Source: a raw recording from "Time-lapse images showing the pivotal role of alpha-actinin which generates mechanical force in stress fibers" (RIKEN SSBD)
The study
The authors express in mouse C2C12 myoblasts either an shRNA against all four isoforms of the actin crosslinker alpha-actinin (a knockdown) or a non-targeting shRNA. The collection holds confocal time-lapses of stress fibers, FRAP of GFP-actin, and 4-hour phase-contrast movies of sparse cells on fibronectin-coated glass or 2.3 kPa polyacrylamide gel.

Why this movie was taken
It is one of several recordings of a single-cell migration assay, made to compare control and knockdown cells on stiff and soft substrates. This one shows live control cells (non-targeting shRNA), seeded sparsely on the soft fibronectin-coated gel and grown overnight. Grey is phase contrast (Nikon BioStation IM, 37 °C, 5% CO2); there is no fluorescence, so actin and alpha-actinin are not labelled. Single panel, 25 frames 10 min apart, 0 to 240 min; 0.441 µm per pixel, field 353 x 265 µm. No stimulus or drug is recorded. Of 7 focal planes 2 µm apart, the sharpest overall is shown throughout. Contrast is fixed, so bright halos can clip; drift and background are uncorrected. Whole-field brightness changes are probably instrumental, and stationary blurred rings or shading probably optical or out-of-focus material (both inferred).

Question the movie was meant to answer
How do individual control myoblasts on a soft gel behave over 4 hours, in shape, protrusions and position, if these change at all?

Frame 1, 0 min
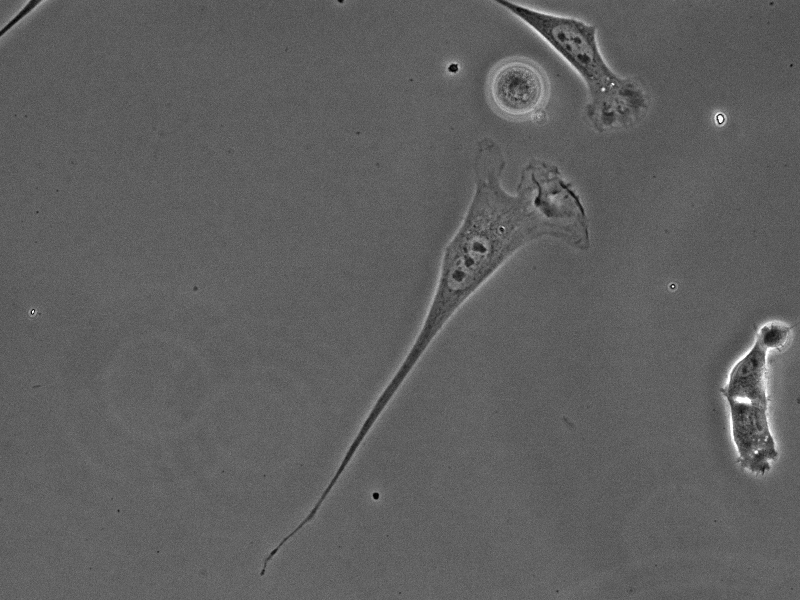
These C2C12 myoblasts are adherent muscle precursors with normal alpha-actinin, here crawling or resting on a soft, fibronectin-coated gel. In such cells, actin polymerisation generally pushes out a thin lamellipodium, integrins grip fibronectin, and myosin II pulls on actin bundles crosslinked by alpha-actinin to bring the body forward and free the rear. A 2.3 kPa gel yields under that pull, which usually limits the growth of adhesions and stress fibers. The movie asks how control cells protrude, hold their shape and move under these conditions.

The central myoblast is already strongly polarised: its nucleus, with several dark nucleoli, sits behind a broad front, while a tail well over 100 µm long tapers away behind it. The front is split into two lobes, and dark curved folds in the larger one are probably membrane ruffles lifting off the gel. The shape suggests travel away from the tail, though one frame cannot show movement. The neighbour above also has a ruffled, fan-like end. A round, grainy cell nearby is probably poorly attached: it lacks the intense halo of control cells rounding up to divide in other recordings of this set, and resembles a round cell that drifted freely in one of them. At the right, two compact, spiky bodies meet at a bright boundary, perhaps recent daughters or simply touching cells.

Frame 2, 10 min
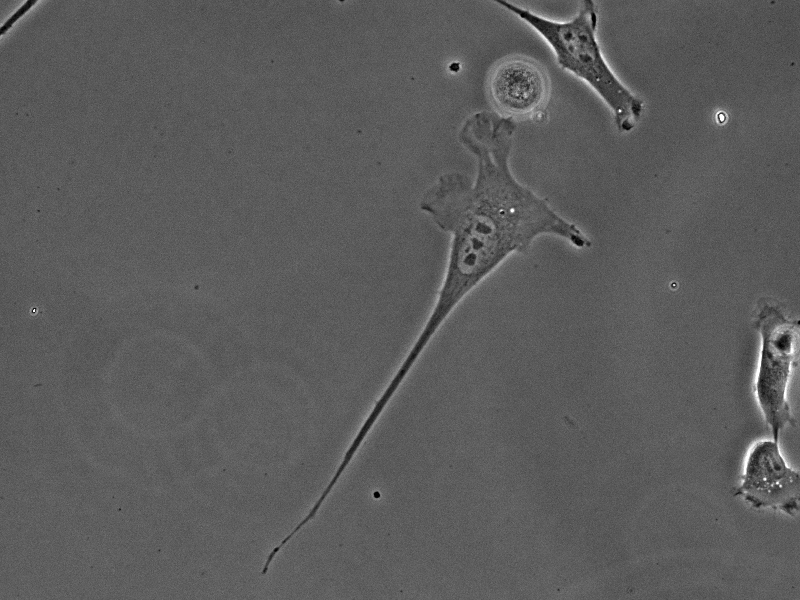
The central myoblast is redistributing its protrusive activity while its body advances. The larger, ruffled lobe has collapsed into a narrow stub with a phase-dense tip, probably retracted, folded membrane and actin. Meanwhile the smaller front lobe has widened and extended roughly 12 µm up to the round cell, and a new lamella has opened on the opposite flank. Actin assembly has probably shifted between competing fronts, perhaps because adhesions under the old lobe failed. The nucleus moved about 9 µm forward while the tail tip stayed put, so the cell is stretching against an anchored rear.

The neighbour above has likewise shrunk its fan to a narrow, dark end. At the right, the paired cells have pulled apart and spread lamellae in opposite directions, leaving a thin connecting strand. This strengthens the case for recent daughters joined by an intercellular bridge, though a retraction fibre between touching cells would look similar. The round cell is unchanged and shows no clear chromosome plate.

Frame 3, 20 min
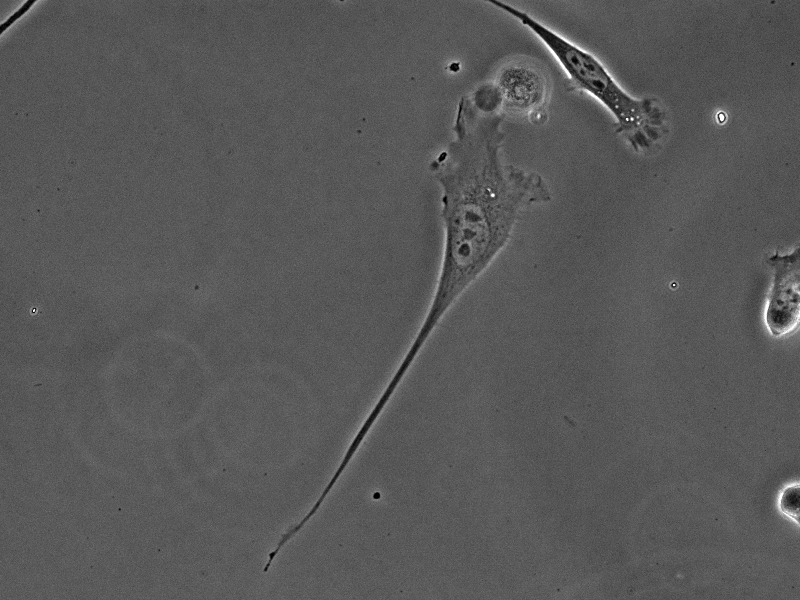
The pair at the right has broken its connection, and each cell's rear has sprung toward its body. The strand is gone, and the upper cell's trailing end has pulled in about 45 µm while its front advanced about 20 µm. The smooth, rounded, haloed rears suggest released tension with myosin-driven contraction. Abscission of an intercellular bridge or rupture of a simple adhesion would look the same here.

The central myoblast has consolidated its front: the side stub has shortened by some 25 µm, the flank lamella has been drawn in to dark, folded nodules, and the cleft between lobes has filled. Its nucleus crept only about 5 µm forward, with the tail tip still anchored, so reshaping outpaced travel. A smooth disc now sits where the front meets the round cell, possibly a bleb.

The neighbour above has lost its upper side process, reopened its fan and moved its nucleus about 13 µm toward it. Its earlier collapse was therefore a pause in protrusion, not a loss of polarity.

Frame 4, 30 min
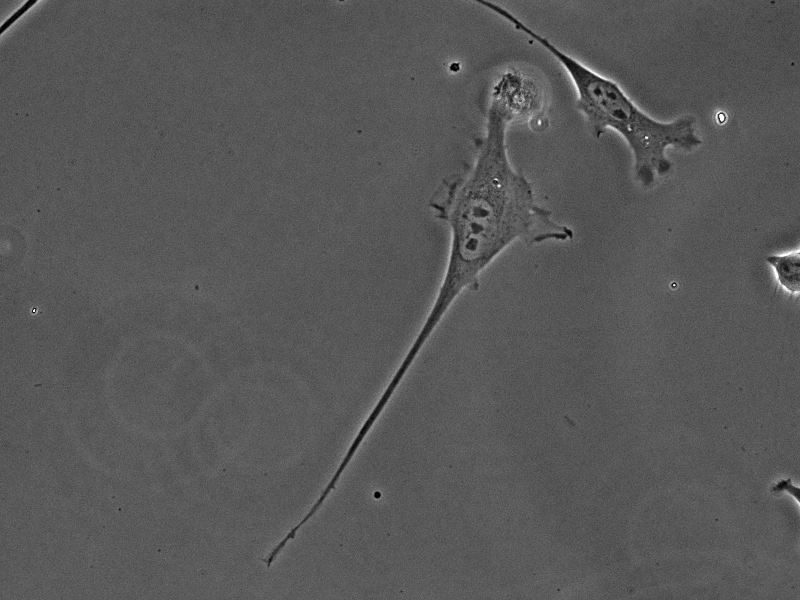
The central myoblast is splitting its protrusion between three sites, and its body gains little ground. The broad front has narrowed to a stalk still reaching the round cell, where dark folds now overlap that cell's edge. The myoblast is probably ruffling onto it, though the round cell's own surface could be changing. Meanwhile, ruffled lamellae have opened on both flanks, one ending in a dark, probably lifted fold. The consolidation at 20 min was therefore brief. The nucleus moved only about 5 µm and the tail tip shortened by about 3 µm, so the rear remains largely anchored. The smooth disc has gone, which fits a transient bleb without proving it.

The neighbour above is travelling efficiently: its nucleus advanced about 17 µm as its fan split into two lobes around a concave edge, probably held taut by contractile actin.

At the right, the upper cell's rear withdrew further, leaving fine, probable retraction fibres. The lower cell now has a ruffled process where its rounded rear had been, suggesting quick re-protrusion after release.

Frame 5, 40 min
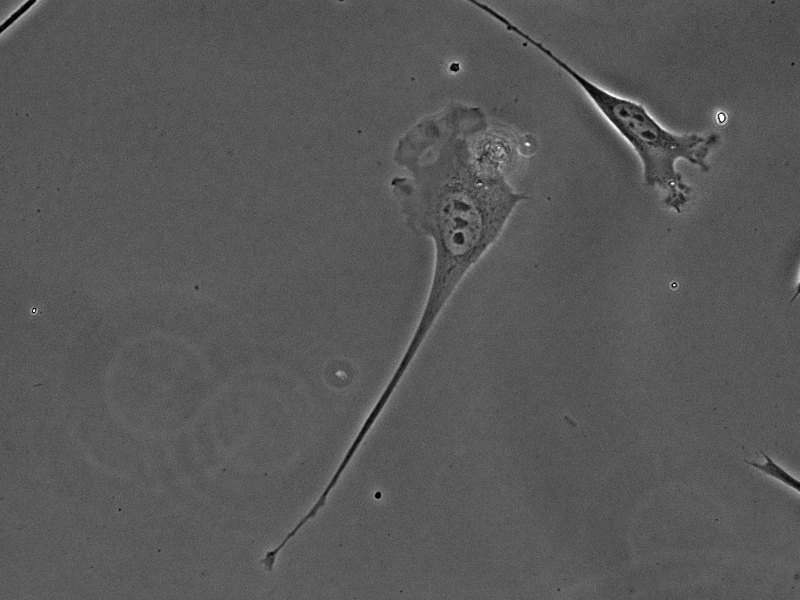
The central myoblast has resolved its three-way competition in favour of one flank. A broad, thin lamella has spread over the side opposite the stalk's former tilt, while the other flank has shrunk to a taut spike. The stalk has collapsed, and the round cell has moved about 28 µm back toward the nucleus. The small disc stuck to it moved only about 11 µm and swung some 70° around it, so the round cell probably rolled as it was drawn back. Retrograde actin flow or stalk contraction could drag it, and rolling means that the gel holds it only weakly; this favours a loose, perhaps dying cell over a firmly seated one. The nucleus shifted about 7 µm, mostly sideways toward the new lamella, while the tail tip stayed anchored: the cell is turning.

The neighbour keeps its pace, its nucleus advancing about 16 µm. It has withdrawn the small side processes, leaving smooth flanks and two ruffled front lobes.

At the right, the upper cell has nearly left the field, whereas the lower cell's process has pushed about 16 µm further in with a forked tip, supporting active re-protrusion after release.

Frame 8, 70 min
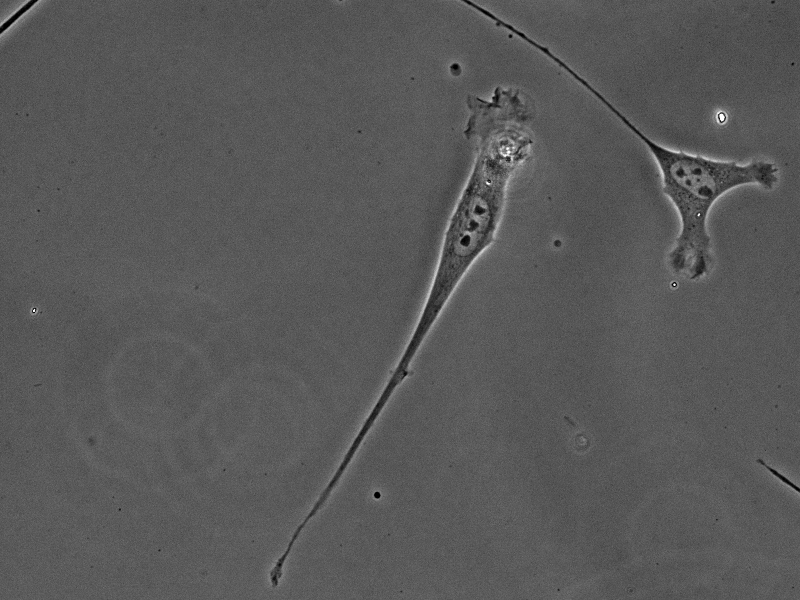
The central myoblast is cycling between spreading and collapse without gaining ground. Its broad flank lamella had already folded into dark nodules by 50 min, ruffled lamellae reopened on both flanks by 60 min, and these too have now withdrawn. That leaves a spindle with one fan beyond the round cell. Such fast turnover suggests that new adhesions fail before they can hold myosin pull, plausibly because the gel is soft; fibroblasts on soft polyacrylamide also ruffle where their edge lacks stable adhesions (PMC4167701). The nucleus shifted only about 6 µm, so the turn I inferred at 40 min was aborted. The tail tip crept about 7 µm rearward, so the rear is held, perhaps weakly protrusive. The round cell stays with the myoblast's front, its rings suggesting it rides above the gel.

The neighbour's nucleus advanced about 34 µm, fast at first and then slower. Its lobes became two diverging, ruffled arms whose tips moved on about 30 µm, so the arms kept pace with the nucleus rather than outgrowing it, while the cleft between them widened. They probably pull against each other and the thinning tail.

At the right, the lower cell's forked tip has narrowed to a spike, so its re-protrusion has stalled.

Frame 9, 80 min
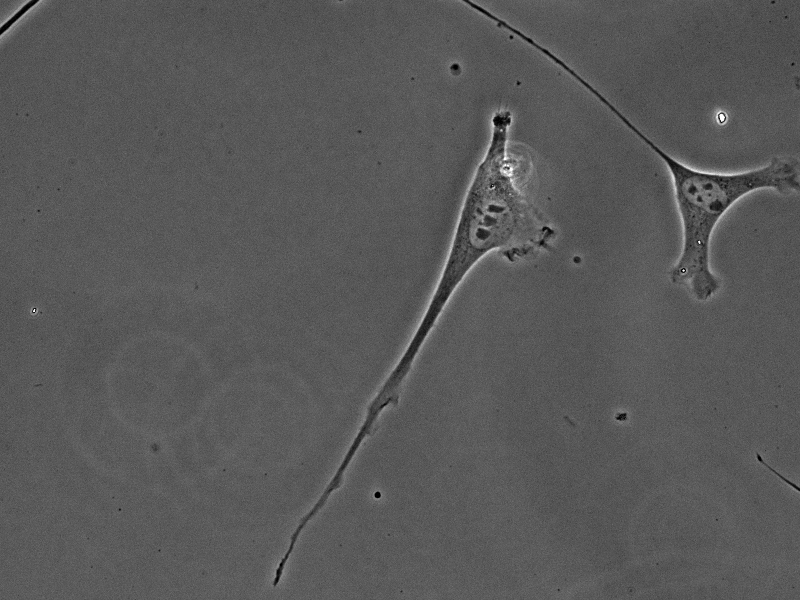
The central myoblast has switched fronts again. The fan beyond the round cell has collapsed about 11 µm to a dark stub trailing fine, probable retraction fibres, while a ruffled lamella has spread roughly 25 µm from the flank beside the nucleus. The nucleus shifted about 7 µm toward it and broadened, as expected if lengthwise tension eased and the body spread sideways. The tail tip is still anchored, but the shaft is less straight and carries small side ruffles, also consistent with lower tension and fresh actin assembly there. The round cell moved about 8 µm back with the failing front, supporting weak anchorage to the gel.

The neighbour instead moves with both arms advancing. Each extends by about 10 µm or more, and the nucleus follows by about 10 µm as the tail lengthens. A particle just outside one arm now lies about 8 µm back, over it, perhaps captured and carried by retrograde actin flow.

The lower cell's spike barely changed.

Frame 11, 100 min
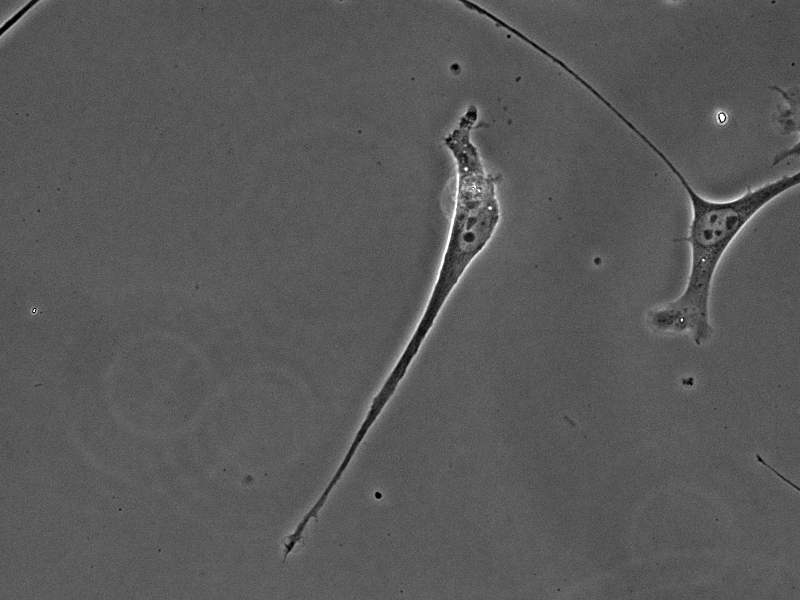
The central myoblast has let part of its rear go for the first time. Its tail tip pulled in by about 17 µm by 90 min, then held, with a small spiky, re-spread end. A weak rear adhesion probably failed under myosin pull. This brought little forward travel: the nucleus moved about 9 µm sideways, away from the flank lamella, which collapsed into dark folds and disappeared. A spike on the opposite flank came and went, and the front drew back about 12 µm before pushing out again by a similar distance as a narrow, folded process. The shaft has lost its side ruffles.

The round cell has moved about 20 µm across the myoblast to lie over the front of the nucleus, strong support for it riding on the cell's upper surface, perhaps carried by rearward actin flow.

The neighbour keeps advancing, its nucleus moving about 15 µm. Its inner arm's tip moved on about 20 µm, opened a fan, then concentrated into a thick sideways lobe, as its tail stayed stretched. Ruffled edges above its outer arm could be that arm's front or another cell.

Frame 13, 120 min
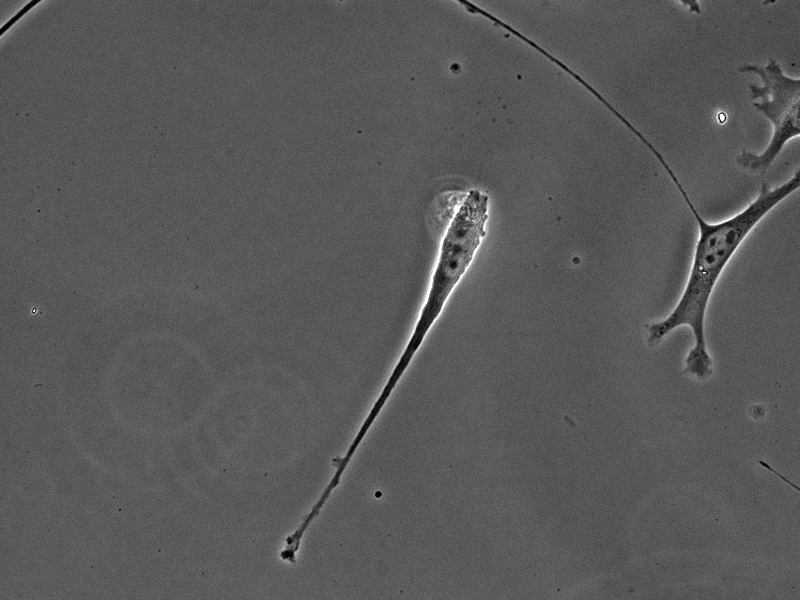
The central myoblast has lost its leading edge and is pulling its body back toward its tail. Its narrow front process shrank to a dark spike by 110 min and was gone by 120 min, leaving a blunt end about 36 µm back. The nucleus moved about 14 µm rearward, mostly in the last 10 min. The front adhesions probably gave way while the rear held, so contraction drew the body toward its remaining anchor. The tail tip stayed put, opening a small fan that then condensed into dark knobs, and a side bud appeared about 45 µm up the shaft. Protrusion at the rear may precede reversal, but is not yet sustained. The round cell stays at the retreating front, now bulging past its side.

The neighbour slowed, its nucleus advancing about 9 µm. Its inner arm has forked around a taut cleft: the sideways lobe narrowed while the other branch's tip moved on about 15 µm and ended in a ruffled knob. The ruffled edges above its outer arm now look like another cell, which advanced about 15 µm with a granular body behind several lobes. The outer arm rises to a small point opposite one of these lobes, perhaps a first contact.

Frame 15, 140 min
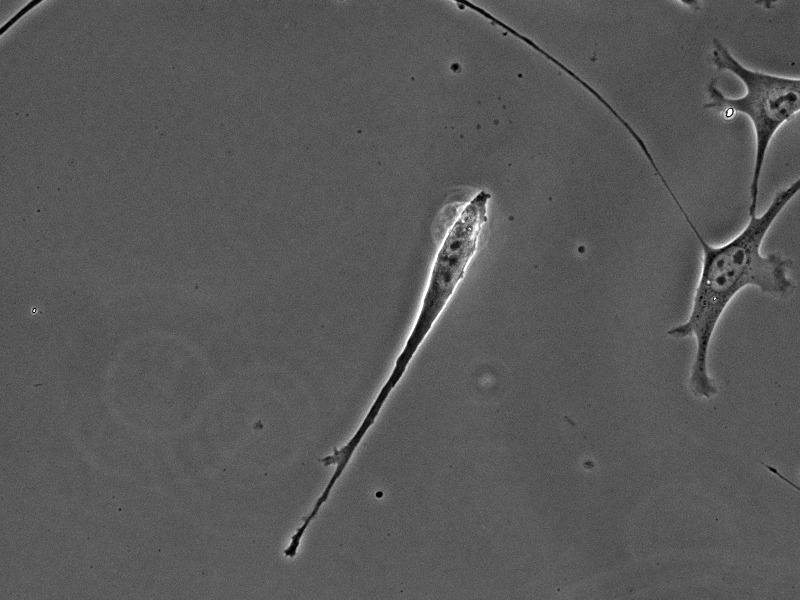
The central myoblast tried to rebuild its front and failed. By 130 min it had pushed a forked, folded process about 12 µm forward, which then collapsed to a dark stub as the nucleus slipped about 6 µm further toward the tail. The tail tip still holds, and its side bud has grown into a branched process about 7 µm longer. Protrusion there now persists but is too small to count as reversal.

The neighbour is redirecting. Its sideways lobe first surged about 13 µm, then withdrew about 22 µm to a spike, while a flank fold opened into a ruffled lamella roughly 20 µm long beside the nucleus. The nucleus moved about 10 µm, partly toward this lamella, and the tail thinned near the body, probably under stretch.

The third cell, now clearly separate with its own nucleus, extended a narrowing arm about 23 µm to the neighbour's outer arm. The neighbour's edge rises to a point there, suggesting adhesion under tension; nothing shows fusion. A particle that had stayed still on the gel shifted about 4 µm toward the third cell's body as a process reached it, so the cell is probably pulling on it, directly or through the gel.

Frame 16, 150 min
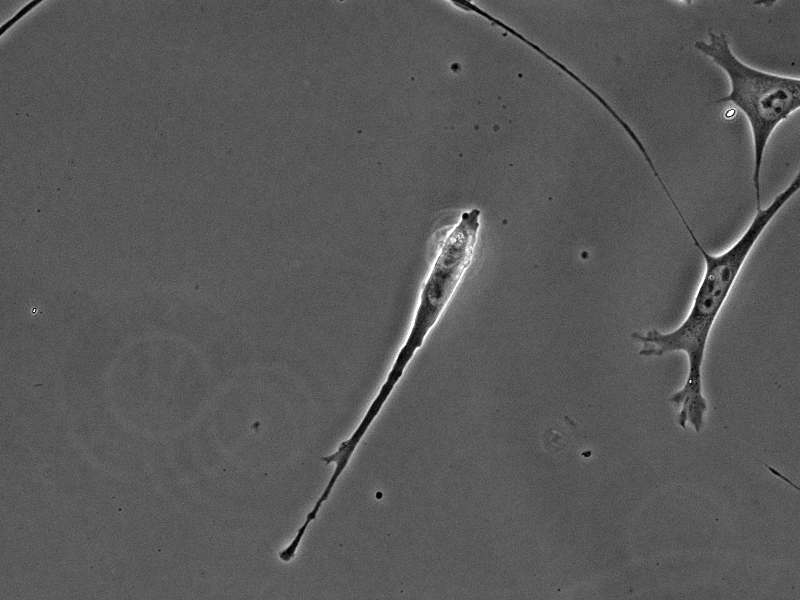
The neighbour has settled its polarity in favour of its original heading. Its flank lamella, about 20 µm long at 140 min, is gone, leaving a smooth, concave edge. Both front branches have surged: the sideways spike re-spread about 16 µm into a ruffled, fingered fork, and the other branch grew by a similar distance. The redirection I inferred at 140 min was therefore transient. The nucleus followed by about 12 µm and became narrower, probably squeezed as the body drew taut between the fronts, outer arm and still-attached tail.

The third cell's arm still touches the neighbour's outer arm but has thinned, suggesting stretch across a persistent adhesion. Elsewhere this cell withdrew one front process to a spike as the other advanced about 8 µm, shifting protrusion between branches.

The central myoblast's blunt front retracted another 9 µm or so, and its body slipped further toward the tail. The tail tip holds, while its side bud has shrunk slightly: still contraction toward the rear anchor, without a new leading edge there.

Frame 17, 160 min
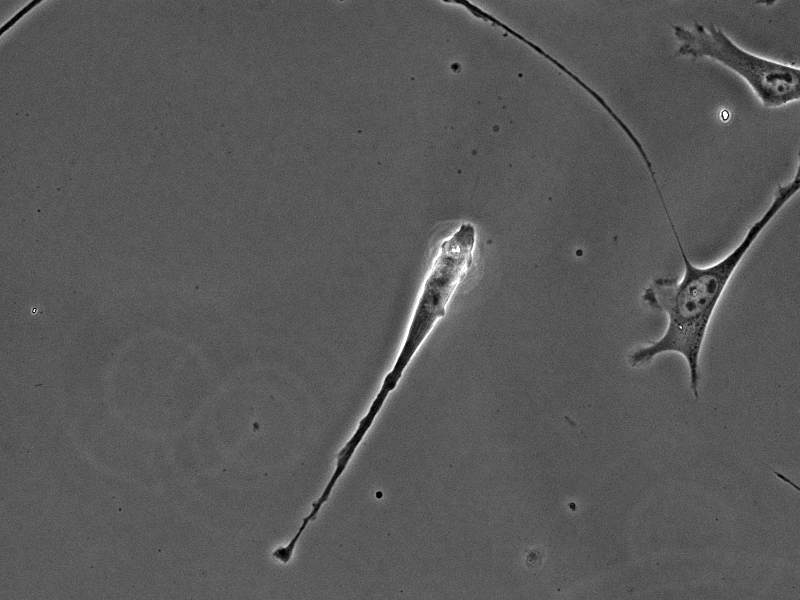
The neighbour has released one pull and swapped fronts again. The third cell's arm has let go of its outer arm and withdrawn completely, leaving a smooth, rounded edge. The neighbour's edge no longer rises to a point there, supporting a tensed adhesion between separate cells rather than fusion. The third cell's opposite, fingered front advanced about 11 µm, which may have added to the pull that broke the contact. The particle beside this cell sprang back just over half of its 4 µm shift as the cell left it, as expected if stretched gel relaxed, though simple release of a tethered particle would look similar.

My 150 min reading that the neighbour had settled its heading was premature: its furthest branch has shrunk about 16 µm to a spike, the sideways fork has narrowed and swung, and a lamella about 16 µm long with dark ruffles has opened beside the nucleus, on the flank opposite the one used at 140 min. Both flanks can therefore protrude. The nucleus moved about 8 µm and broadened, fitting reduced lengthwise tension. The tail nevertheless remains attached, its part next to the body drawn to a thread.

The central myoblast's blunt front slipped back about 6 µm more. Its tail tip holds and has re-spread slightly, but the side bud has almost vanished, weakening the case for reversal.

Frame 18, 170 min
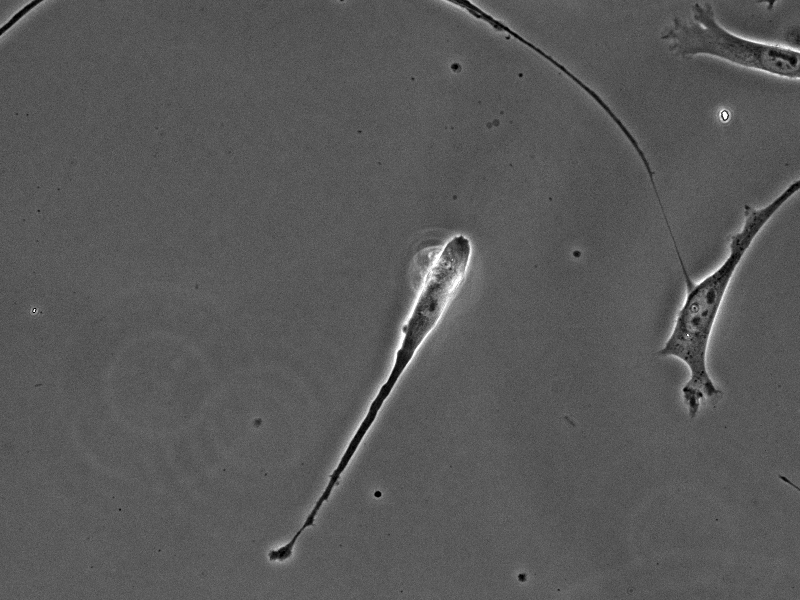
The neighbour has concentrated protrusion at its furthest front again, so the 160 min front swap was brief. The lamella beside its nucleus is gone and the sideways fork has withdrawn about 12 µm to a taut point. The former spike has re-spread into a ruffled fan about 9 µm further on, and small ruffles have opened along the outer arm. The nucleus followed by about 6 µm. Its tail thread lengthened by about 12 µm, yet the thicker, curved tail beyond it barely moved, so the gel probably holds that part while the thread takes the stretch.

The third cell's nucleus moved about 10 µm away from the broken contact, and its fingered front crept forward, consistent with its release from the neighbour.

The central myoblast's front slipped back about 6 µm more. Its tail tip pushed out a ruffled knob by about 3 µm, so rear protrusion persists only weakly. The round cell has swung out over the myoblast's side, still loosely carried.

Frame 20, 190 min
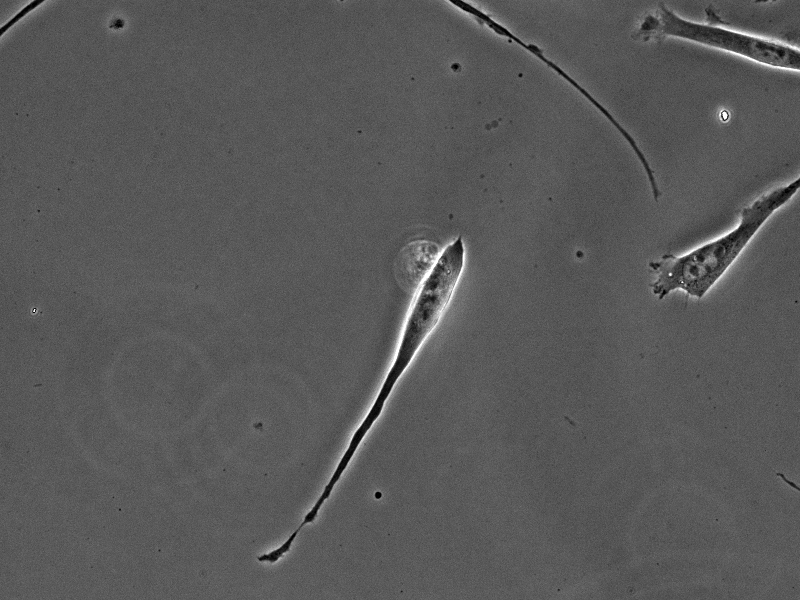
The neighbour has lost its tail and then been pulled back toward its outer arm. By 180 min the tail thread had faded and thinned to near breaking, and a small ruffled process rose from the body at its base. By 190 min the thread was gone, yet the thicker curved tail stayed on the gel, ending about 10 µm further along the thread's old path. This supports a firmly held rear and a weak thread that failed. The tail is probably a severed fragment, though it could belong to a cell outside the field.

Release did not free the neighbour to go forward. Its furthest fan collapsed as the sideways fork surged about 14 µm, then that front withdrew too, leaving short ruffles and fine retraction fibres. The nucleus moved about 20 µm backward, faster in the second interval, as the outer arm broadened with ruffles. Front adhesions probably failed against the arm's pull.

The third cell's front narrowed and advanced about 10 µm. The central myoblast's retreat has paused: its front holds as a point, while its tail tip crept out about 5 µm.

